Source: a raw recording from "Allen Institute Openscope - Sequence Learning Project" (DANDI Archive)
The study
Head-fixed mice passively watched three 2 s greyscale natural movie clips (A, B, C) before, during and after training on the fixed sequence A-B-C, while two-photon microscopy imaged four visual cortical areas at two depths each. It asks whether neurons come to predict a learned sequence, and whether this is common to several areas.

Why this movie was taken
One of many recordings, not chosen for its content. Awake female mouse 686385 (164 days; Cux2-CreERT2;Camk2a-tTA;Ai93), area LM, 185 µm deep, 67 min into a training session (two earlier on record), in the random-order part after 500 A-B-C repeats. GCaMP6f in upper-layer excitatory neurons brightens when a cell fires. Left: fluorescence, fixed contrast. Right: same field, dF/F against each pixel's clip median, 0% black to +35% white; decreases are not shown, and flickering speckle is noise. 142 frames, about 0.42 s apart, each averaging 4 raw frames; smoothed, motion-corrected; 1.17 µm per pixel. Mean running speed 0 throughout. Onsets (s): A 8.8, 22.8, 26.8, 32.8, 38.8, 44.8, 46.8; B 36.8, 42.8, 56.8; C -1.2, 0.8, 2.8, 6.8, 10.8, 20.8, 24.8, 34.8, 40.8, 48.8, 54.8, 58.8; grey 4.8, 12.8-20.8, 28.8-32.8, 50.8-54.8.

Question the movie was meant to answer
Which cells, if any, change fluorescence, when, and does this relate to the clip or grey screen shown?

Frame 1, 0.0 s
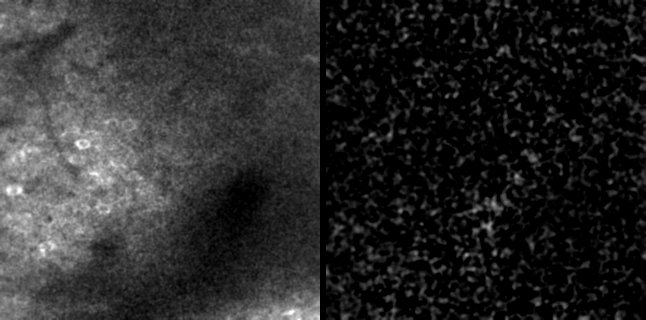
Excitatory neurons of layer 2/3 in area LM, a higher visual area receiving strong input from V1, lie here 185 µm below the brain surface. Each soma carrying GCaMP6f appears as a ring, because the indicator fills the cytoplasm but is largely kept out of the nucleus. The haze between somata is neuropil, the dendrites and axons of many labelled cells. Dark bands and patches are probably blood vessels, or shadows of vessels nearer the surface, so resting cells show best in the better-lit tissue to one side, although a firing cell could still stand out in the dim tissue.

When such a neuron fires, calcium enters through voltage-gated channels and GCaMP6f brightens within tens to hundreds of milliseconds, then fades over roughly a second. Upper-layer firing is typically sparse. The experiment asks whether, after 500 A-B-C repeats, cells respond to a clip itself or to its place in the learned order, now that order is random.

The mouse is stationary, 1.2 s into clip C. No soma stands clearly above its own median: the brightest rings show no matching dF/F increase, so their brightness reflects baseline calcium or indicator level. A loose, faint cluster beside the large vessel shadow may be weak neuropil or dendritic activity, but one frame cannot separate it from noise.

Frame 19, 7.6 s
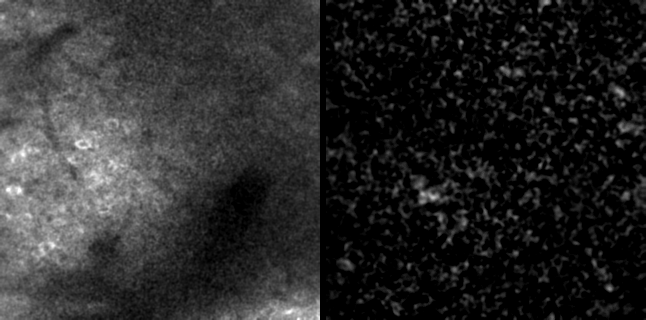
Two neurons in the dim tissue fire early in every presentation of C shown so far, the first sign of drive by the clip. At 1.3 s, about 0.5 s into a C, three somata give bright GCaMP6f rises: one toward the field edge (the edge cell), one between it and the large vessel shadow (the central cell), and a third nearer the upper lit tissue. None shows clearly at rest. The edge and central cells rise again at 2.9 s and peak at 3.4 s, 0.6 s into the next C. After a grey interval the edge cell saturates at 7.1 s, 0.3 s into C, with the central cell weaker. Each burst fades while the clip still plays, and the third soma does not repeat.

Other cells keep different times. A soma at the border of the lit tissue brightens at 0.8 and 2.9 s, just as one C gives way to the next. One at the lower field edge saturates at 2.1 s, late in C, and an elongated neighbour brightens at 3.8 s.

Grey brings only weak rises, including the central cell at 5.0 s. A modest patch in the lit tissue now is perhaps soma plus neuropil. Only C and grey have been shown, so selectivity among clips is still unknown.

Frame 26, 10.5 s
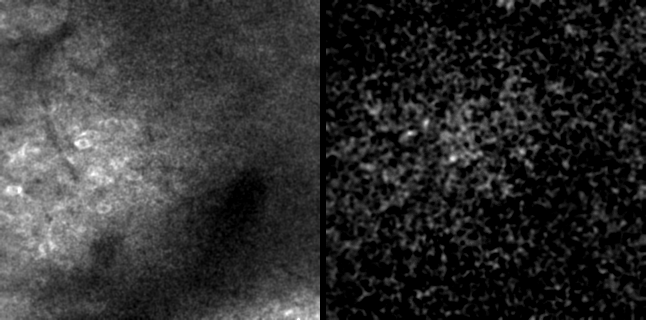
Clip A, shown here for the first time in the movie (from 8.8 s), coincides with brief firing in a different set of neurons, while the edge and central cells that fired in each C stay silent. Nothing stands out in the last second of C or at 9.2 s. By 9.7 s, 0.9 s into A, two separate cells have brightened: one near the upper field edge, and one in the well-lit tissue whose GCaMP6f ring now stands out. At 10.1 s the upper-edge cell has faded and the ring is dimming, while a third soma beside the thin vessel brightens. This staggered order would fit cells driven by different moments of A, but one presentation cannot exclude spontaneous firing.

By 10.5 s all three are weak or gone, consistent with few spikes each. A diffuse rise of about 3-4% now covers much of the lit tissue. The cell pattern stays in place, so sideways brain movement does not explain it; shared neuropil input or a slight change of focal depth could. The patch at 7.6 s vanished by 8.0 s, so it was no sustained response to C.

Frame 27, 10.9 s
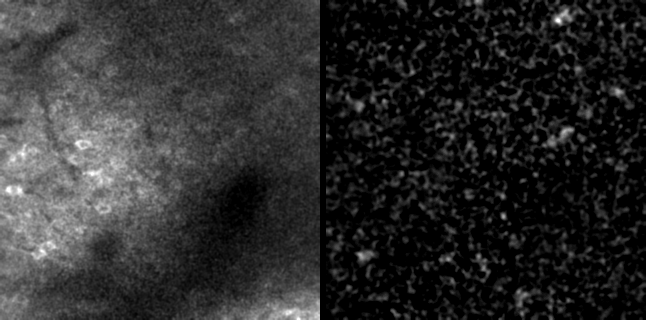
The neurons that fired in earlier C clips begin to brighten as C returns (10.8 s), this time after A. The edge and central cells show partial GCaMP6f rises together, as they did at 2.9 s, also 0.1 s into C, just before a full response. A small soma beside the thin vessel rises weakly with them. The clip seems very young for this, but each frame averages about 0.4 s, so a response that is just starting can fall within it. Their silence through A makes spontaneous coincidence less likely.

The clearest new rise is a different soma, in the dim tissue near the upper field edge. It took no part in the earlier C responses, so late A, the clip change or spontaneous firing could explain it. One of a pair of ringed somata low in the lit tissue also brightens modestly.

The diffuse rise over the lit tissue disappears within this one 0.4 s step without any sideways displacement of the cells. It was therefore brief and shared, as synchronous neuropil activity would be, though a small focus change cannot be excluded.

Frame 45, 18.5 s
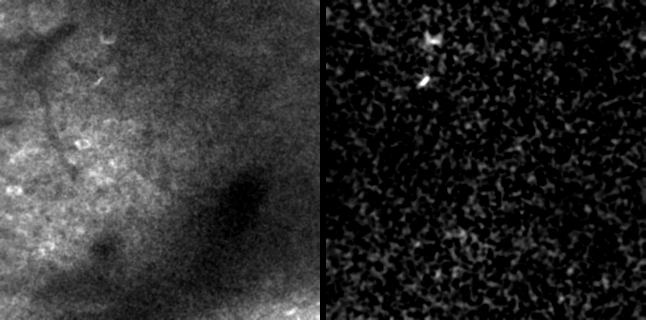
The C that began at 10.8 s drives a strong, synchronous response, and individual neurons then keep firing through grey. At 11.3 s, 0.5 s into C, the edge and central cells saturate together with the brightest ringed soma of the lit tissue; a small soma beside the thin vessel and a cell on the field margin join them. The edge and central cells have now fired in every C shown, and within about 0.5 s they are fading. The central cell brightens again at 13.0 s, 0.2 s after C gives way to grey, as at 5.0 s, so it may also respond to that change.

Other firing is unsynchronised. A dendrite-like structure rises at 13.4 s and a different soma at 14.7 s. At 16.0 s a soma in the lit tissue saturates, with thin processes lit beside it, probably its dendrites carrying calcium from back-propagating spikes, and a neighbour at the field edge is bright too; both are nearly back to baseline by 17.2 s. A cell near the upper vessel glows at 12.2 s, late in C, and more strongly at 18.1 s and now, deep in grey, which argues against an exclusive response to C. The short bright streak beside it is probably a dendrite. These scattered events look spontaneous, unlike the early-C group.

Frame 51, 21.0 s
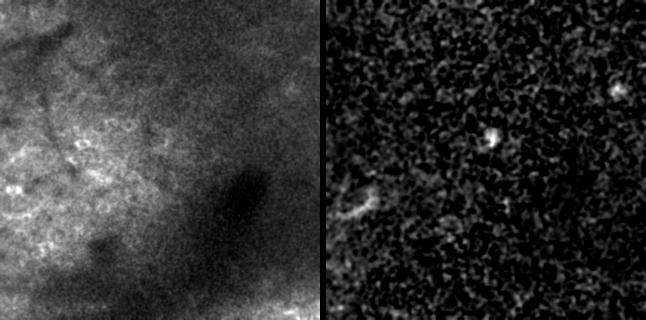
Firing remains sparse through the rest of the grey screen, then neurons brighten as C begins at 20.8 s. The cell near the upper vessel and the neighbouring streak lose their GCaMP6f signal between 18.5 and 18.9 s, just as other structures light up: a soma beyond the large vessel shadow, a smaller spot, and in the lit tissue a small round spot and a branched process, probably dendritic. The process lies where one rose at 13.4 s, also in grey. These are almost gone by 19.3 s, implying few spikes each, and no strong transient follows until 20.6 s.

At 21.0 s, about 0.2 s into C, the edge cell rises in the same place as in each earlier C, after 8 s of grey in which it stayed near baseline. A clip-driven response is therefore more likely than the kind of chance joint event seen at 18.9 s. A second soma, closer to the lit tissue and not part of the earlier C responses, rises with it, as does a curved process in the lit tissue, probably a dendrite.

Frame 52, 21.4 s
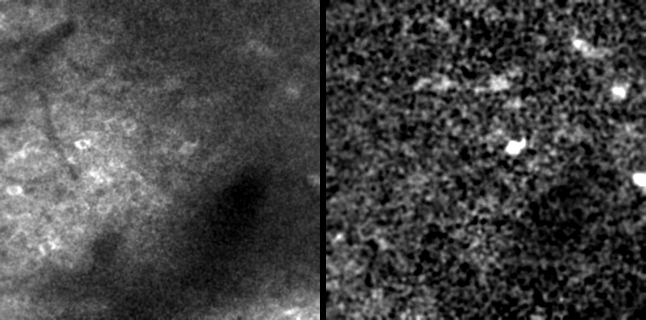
The early-C response widens at 0.6 s into the clip, recruiting cells that were quiet in earlier presentations. The edge cell, already rising at 21.0 s, brightens in place, its fifth response in the five C clips whose onset we have seen. Two other dim-tissue somata go from little signal to saturating dF/F within one step: one close to the lit tissue, and one on the field margin that also rose at 3.4 and 11.3 s, again early in C. An elongated structure above the edge cell, perhaps a cell with its dendrite, and a softer patch near the upper middle light up as well. The soma near the lit tissue is a neighbour, about two soma widths from the one seen 0.4 s earlier. It is not the central cell of earlier clips, which rises only weakly this time. So a stable core seems to be joined by a variable set of partners.

A milder rise, about 8% in both dim and lit tissue, spreads over the field. The cells keep their positions and sharpness, so defocus is an unlikely cause. Synchronous neuropil input is plausible; in mouse V1, neuropil signals are coherent over at least 200 µm [PMC5519560].

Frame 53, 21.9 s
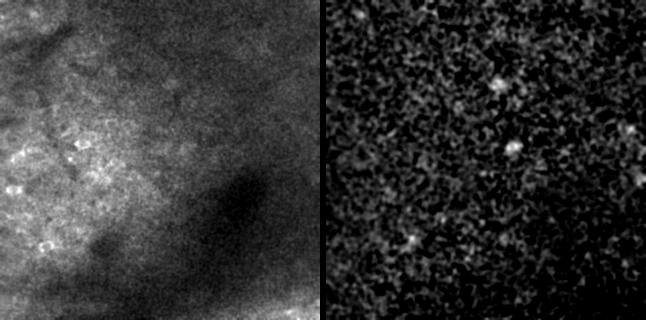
The group response is ending 1.1 s into C while the clip still plays, so these neurons fired briefly around one moment rather than throughout it. The soma near the lit tissue keeps a reduced GCaMP6f signal in the same place and the cell on the field margin a weaker one, as expected when spiking stops and calcium is cleared. The edge cell, which began rising first, is down to a faint trace, repeating its time course in earlier C clips, and the elongated structure above it is gone.

A softer, soma-sized patch that rose with the group near the upper middle persists, now more compact, so it is probably another cell. Small spots between the edge and margin cells and in the lit tissue are perhaps new, weaker activity, but near noise.

The rise across the field has roughly halved in this step. It follows the group's own rise and fall, and the tissue pattern has not moved, which fits shared input to the neuropil during early C better than tissue movement, though a small change of focal depth remains possible.

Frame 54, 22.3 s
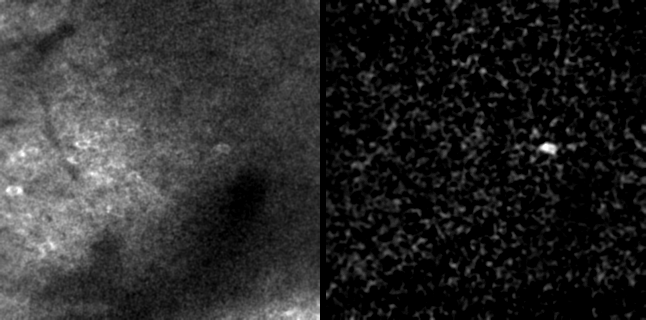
Activity passes from the earlier group to a single neuron 1.5 s into C. One soma in the dim tissue, above the large vessel shadow, goes from little signal to near-saturating dF/F within one step, and its GCaMP6f now outlines a ring with a dark nucleus, confirming a cell body rather than a dendrite or neuropil. It lies about 40 µm, roughly three soma widths, from the soma that saturated at 21.4 s, and farther still from the one seen at 21.0 s, so it is a separate cell from both. It is also distinct from the central cell of the earlier C clips, which lies nearer the field edge. A strong burst is likely, perhaps driven by a later moment of C, but it did not fire in the five earlier C clips, so spontaneous firing is quite possible.

The soma near the lit tissue, the softer patch near the upper middle and the margin cell's remnant are gone, so the group's response ends before the clip does. The field-wide rise has gone too, and the tissue looks as it did before C began.

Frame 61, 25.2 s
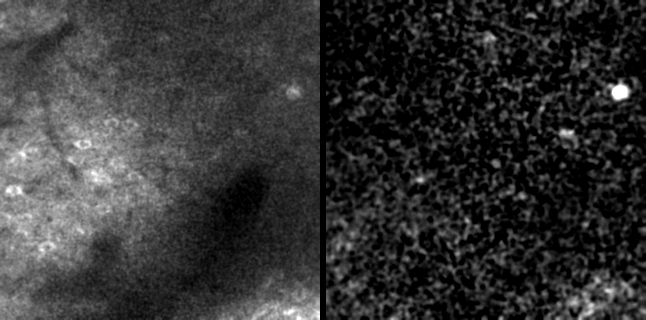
Different neurons take turns firing as A plays (from 22.8 s), and then C returns (24.8 s) and the edge cell answers again. The soma that fired at 22.3 s is a faint remnant at 22.7 s, late in C. At 23.1 s, 0.3 s into A, a soma in the upper lit tissue brightens strongly and is gone by 23.5 s, when two weaker spots appear nearby. At 24.4 s, 1.6 s into A, two neighbouring somata near the field corner are bright; by 24.8 s one is fading while the other is brighter.

A cell near the upper edge rises at 24.8 s, right at the switch to C. It is not the one seen at 10.9 s, which lies nearly 90 µm away, but it matches a soma that rose at 2.9 s, also as a C began. A very early response to C is possible; so is late firing in the preceding clip.

Now, 0.4 s into C, the edge cell saturates, its sixth response in six C clips, after silence throughout A. The central cell of the earlier clips brightens more weakly beside it. The saturating partners of 21.4 s stay quiet, so recruitment around this pair varies. A diffuse rise in the lower corner may be neuropil.

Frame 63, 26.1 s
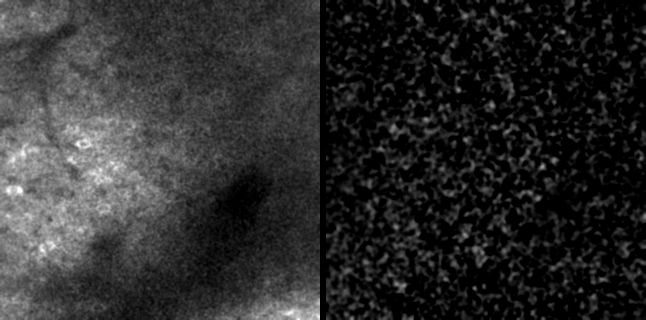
The edge cell stops firing and its calcium clears while C is still playing: its GCaMP6f signal is still bright at 25.6 s, 0.8 s into the clip, and gone by 26.1 s. That fits one short burst near clip onset. The cell has now fired early in all six C clips whose onset we have seen, following C, grey or A, and not during A or grey, which makes a response to C itself very likely. The central cell, its weaker partner this time, had already faded by 25.6 s, so the two do not decay together. The upper-edge cell dims over the same second. The strongly firing partners of 21.4 s show no clear transient through 1.3 s of C, so the response is cell-specific and, beyond this pair, variable.

No soma stands out now. The later moment of C at which a single cell burst at 22.3 s has not quite arrived. The tissue pattern is unchanged, so the quiet is unlikely to be caused by lost focus.

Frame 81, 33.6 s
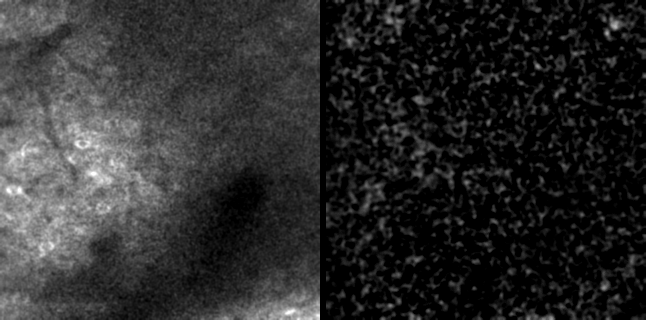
Sparse firing continues through A (from 26.8 s), the grey screen and a new A (from 32.8 s), with no group common to the two A clips and nothing from the edge and central cells that fire in C. At 27.3 s, 0.5 s into A, one soma-sized rise appears below the large vessel shadow. By 28.6 s it is gone, and a lit-tissue soma and another in the dim upper tissue, close to the edge cell, are bright instead. The lit-tissue soma saturates at 29.0 s, just after A ends; both are silent at 29.8 s, in grey.

Without a clip, an upper dim-tissue neuron is strongly active at 31.1 s, beside activity near the lower corner. It lies where an elongated structure glowed in C at 21.4 s, so that cell is not exclusive to C. At 32.4 s two compact spots, a streak and a softer patch light together near the upper vessel. Their small size suggests dendrites rather than somata, perhaps from one active cell, and their timing in grey favours spontaneous firing. At 32.8 s a soma beyond the vessel shadow also brightens.

Now, 0.8 s into A, only a faint patch remains near the vessel and an upper-corner cell rises weakly.

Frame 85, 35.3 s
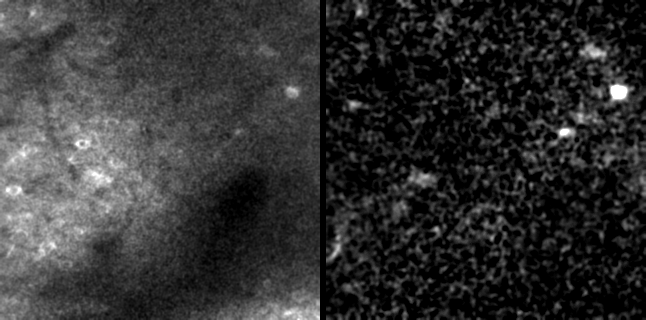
The paired response returns early in C (from 34.8 s): the edge cell goes from nothing visible at 34.9 s to saturating dF/F at 35.3 s, 0.5 s into the clip, and also stands out in the fluorescence. The smaller bright spot between it and the vessel shadow is the central cell, rising in the same place as in earlier C clips. Both have now fired in all seven C presentations whose onset we have seen, so visual drive is far more likely than chance. A softer patch above the edge cell lies where a neuron fired in grey at 31.1 s and in C at 21.4 s, so it may be recruited by C but not only by C. A small soma beside the thin vessel, active at 3.4 and 11.3 s, rises weakly as well.

Late A recruits other cells one at a time: a patch in the lit tissue at 34.0 s, then a soma beyond the large vessel shadow at 34.5 s, gone by 34.9 s. The weak spot at 34.9 s comes very early for C to drive it. A patch in the lit tissue now lies where a soma burst at 29.0 s, so weak firing of that cell is plausible.

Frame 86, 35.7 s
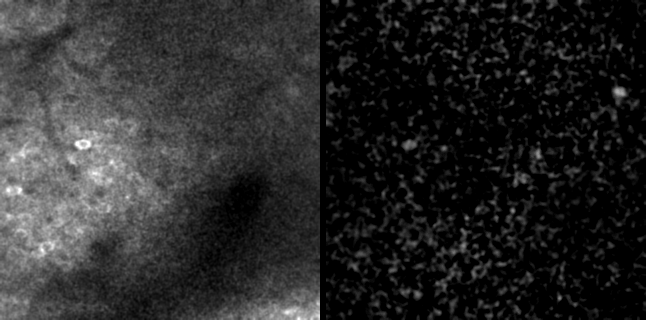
The edge cell has stopped firing strongly 0.9 s into C, and its calcium is clearing while the clip still plays. Its GCaMP6f signal drops from saturation to a modest remnant in the same place within one 0.4 s step, and the soma barely shows now in the fluorescence. A rise within about 0.3 to 0.6 s and decay around 1 s have occurred in every C shown, which suits a brief drive from an early feature of the clip better than a sustained response to C.

The central cell is almost back to baseline and the softer patch above the edge cell is gone, and no other dim-tissue cell takes over; faint patches there are near noise. In the lit tissue, one ring shows a mild rise. It is the ringed soma that saturated in C at 11.3 s, so weak firing here is plausible, with a cell that joins the response strongly in some repeats and hardly at all in others. The tissue is otherwise unchanged.

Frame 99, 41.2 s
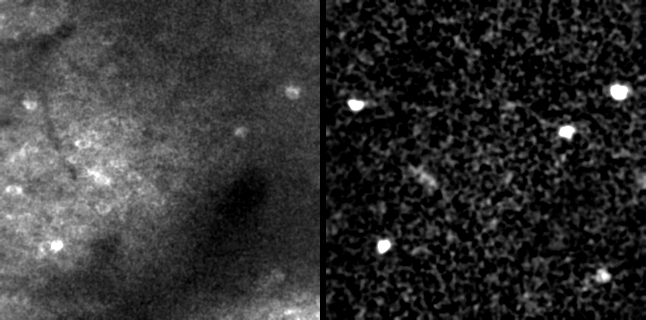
A larger group fires together 0.4 s into C (from 40.8 s). The edge and central cells both saturate, in the same places as before, completing eight responses in eight C presentations. C has followed C, grey and A on these occasions, which suggests they respond to the clip rather than the learned order. Two lit-tissue somata saturate too, one beside the thin vessel that also joined at 3.4, 11.3 and 35.3 s, and one of the low ringed pair; a cell near the lower corner is bright as well. The elongated lit-tissue patch lies where a soma burst at 29.0 s and glowed at 35.3 s, so it is probably weak firing.

Late in the preceding C, a dendrite-like spot seen at 13.4 and 18.9 s glows again (36.1-36.6 s). The first B (from 36.8 s) then coincides with a succession of single cells: a dim-tissue soma at 37.0 s, a lower lit-tissue soma at 37.4 s, a ringed soma near the border of the lit tissue at 37.8 s, and a soma near the field edge with a lit process, probably dendritic, at 38.2-38.7 s. Such a chain could tile B, but one showing cannot establish that. No strong transient appears at 39.5 or 40.3 s, during A.

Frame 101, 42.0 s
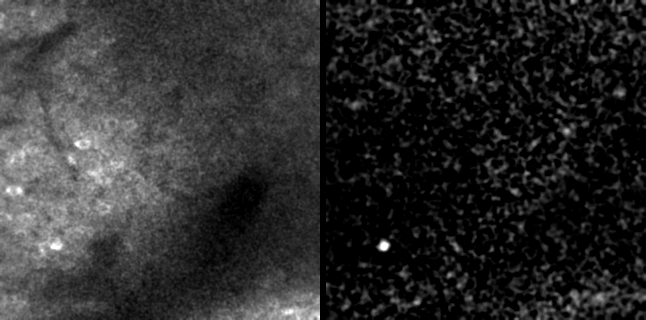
The group response to C winds down over 0.8 s while the clip still plays, but its members do not fade together. The lower-corner cell is nearly gone by 41.6 s, 0.8 s into C. The edge cell is dimming then but still bright, while the central cell and the soma beside the thin vessel remain close to saturation. By 42.0 s all three have only weak remnants, as expected when spiking stops and calcium is cleared. The edge and central cells thus repeat their usual time course, slightly prolonged after this stronger response, which supports brief drive by an early feature of C.

The exception is one soma of the low ringed pair, still saturating 1.2 s into C while its partner shows no clear rise. It may have fired more spikes or kept firing, but because dF/F clips at 35%, a larger peak could already be decaying unseen; its smaller bright area fits some decline. The elongated patch in the lit tissue has gone with the rest of the group. No new soma clearly takes over.

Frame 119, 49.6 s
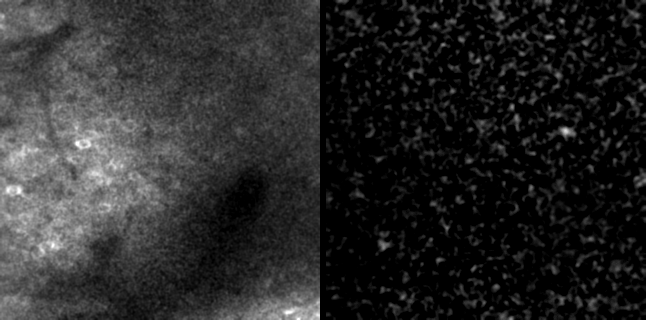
C (from 48.8 s) again recruits the central cell early, but its usual partner almost fails. At 49.2 s, 0.4 s into the clip, the central cell saturates, while the edge cell shows only a faint rise, its weakest response of nine C clips. By 49.6 s the central cell is already fading in the same place, and the low ringed-pair soma has a weak patch. The two cells therefore vary independently. In mouse V1, responses to repeated movie clips likewise keep their timing while their gain changes across weeks [PMC8397750].

A ringed soma near the border of the lit tissue saturates at 42.9 s, right as B starts; it also fired 1.0 s into the first B, so its timing is inconsistent. A small lit-tissue rise follows at 43.3 s, and nothing at 44.6 s. From 45.4 s, 0.6 s into A, another lit-tissue soma fires strongly and stays bright at 45.8 s, while a nearby streak, probably a dendrite, lights up. Late in that A, at 46.7 s, the soma at the lower field edge that fired at 2.1 s brightens. The next A brings only two soft dim-tissue patches, at 47.1 and 48.3 s, plus a small spot. Cells seen during A and B thus remain inconsistent, whereas edge and central cells stay silent in both clips.

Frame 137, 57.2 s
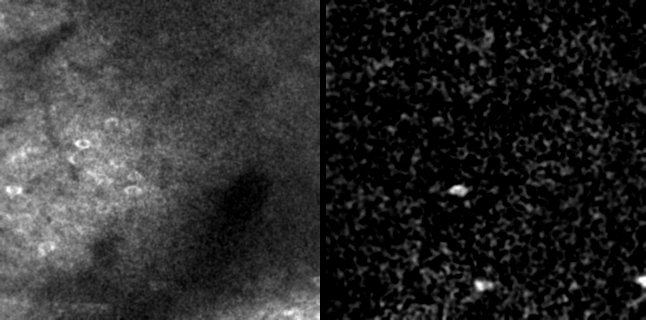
C (from 54.8 s) drives the edge and central cells again, their tenth response in ten presentations. Both rise at 55.1 s, and at 55.5 s, 0.7 s into the clip, the edge cell is near saturation with one low ringed-pair soma and the field-margin cell also bright. The ringed-pair soma is still bright at 55.9 s, when another lit-tissue soma joins.

Before that, as the previous C gave way to grey, the central cell fired strongly at 51.3 s, 0.5 s into grey, as it did more weakly at 5.0 and 13.0 s after the other two C-to-grey switches. The soma beside the thin vessel peaks just after it, at 51.7 s. Single cells follow at 53.0 and 54.2 s, probably spontaneously.

A border ringed soma saturates at 56.7 s, late in C. Now, 0.4 s into B (from 56.8 s), three others are bright. The ringed soma at the edge of the lit tissue also rose at 0.8, 2.9 and 50.9 s, each time just after a C ended, so late C or its end is a likelier cause than B. The soma low in the dim tissue also fired just after the first C-to-B switch, at 37.0 s, so B may drive it. The third lies at the field edge.

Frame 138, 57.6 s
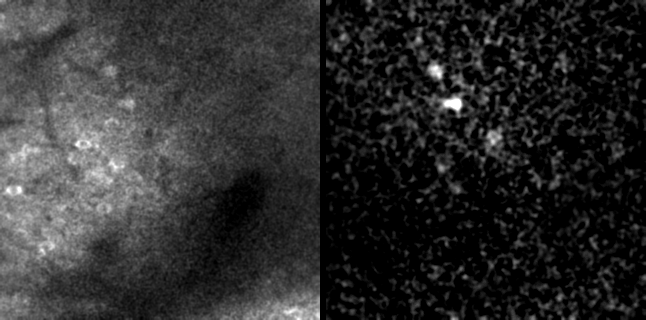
Activity in B passes to a different set of neurons 0.8 s into the clip. A soma in the upper part of the lit tissue goes from nothing visible to saturating dF/F within one step, which suggests a burst of spikes; a short extension is perhaps the base of a dendrite. A second soma above it brightens nearly as much, and a third, at the dim-tissue border, shows a ring-like rise. None of these is tied to B by earlier evidence: the first lies at about the place of a cell that fired in grey at 54.2 s, the second where a soma fired in C at 1.3 s, the third where one rose in C at 21.0 s, and neither earlier B showed this group. Spontaneous or shared network activity is therefore as likely as a late feature of B.

The three neurons of 57.2 s are gone, apart from a faint trace at the ringed soma, which fits brief firing. The cells keep their positions and overall sharpness between the two frames, so a change of focus is unlikely to explain such strong, separate signals.

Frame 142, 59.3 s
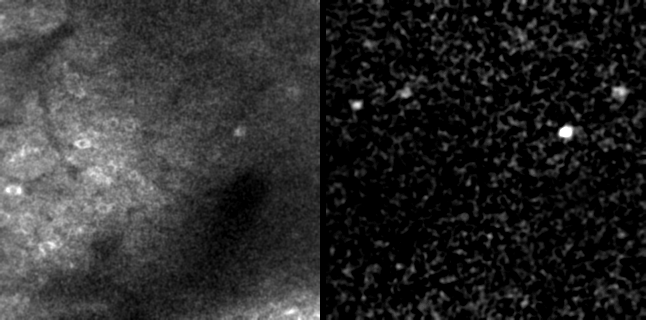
C again recruits its two reliable neurons early, 0.5 s after onset at 58.8 s, and this is the only C in the movie to follow B, as in the trained order. The central cell goes from nothing visible to saturating dF/F in one step and appears in the fluorescence too, implying a burst of spikes. The edge cell rises with it, though less than in most clips. Both lie where they did in every earlier C, making eleven responses in eleven presentations with a visible onset. The small soma beside the thin vessel, which joined at 11.3, 35.3 and 41.2 s, is bright again. One B-to-C transition shows no obvious loss or gain in response, but it cannot test learned order.

A lit-tissue soma saturates at 58.8 s with a partial ring, too early for C to drive it, so late B or spontaneous firing is likelier; only a modest remnant persists now.

The 57.6 s group had gone by 58.0 s, and late B was otherwise quiet. Across the movie, early C gives the most repeatable activity.

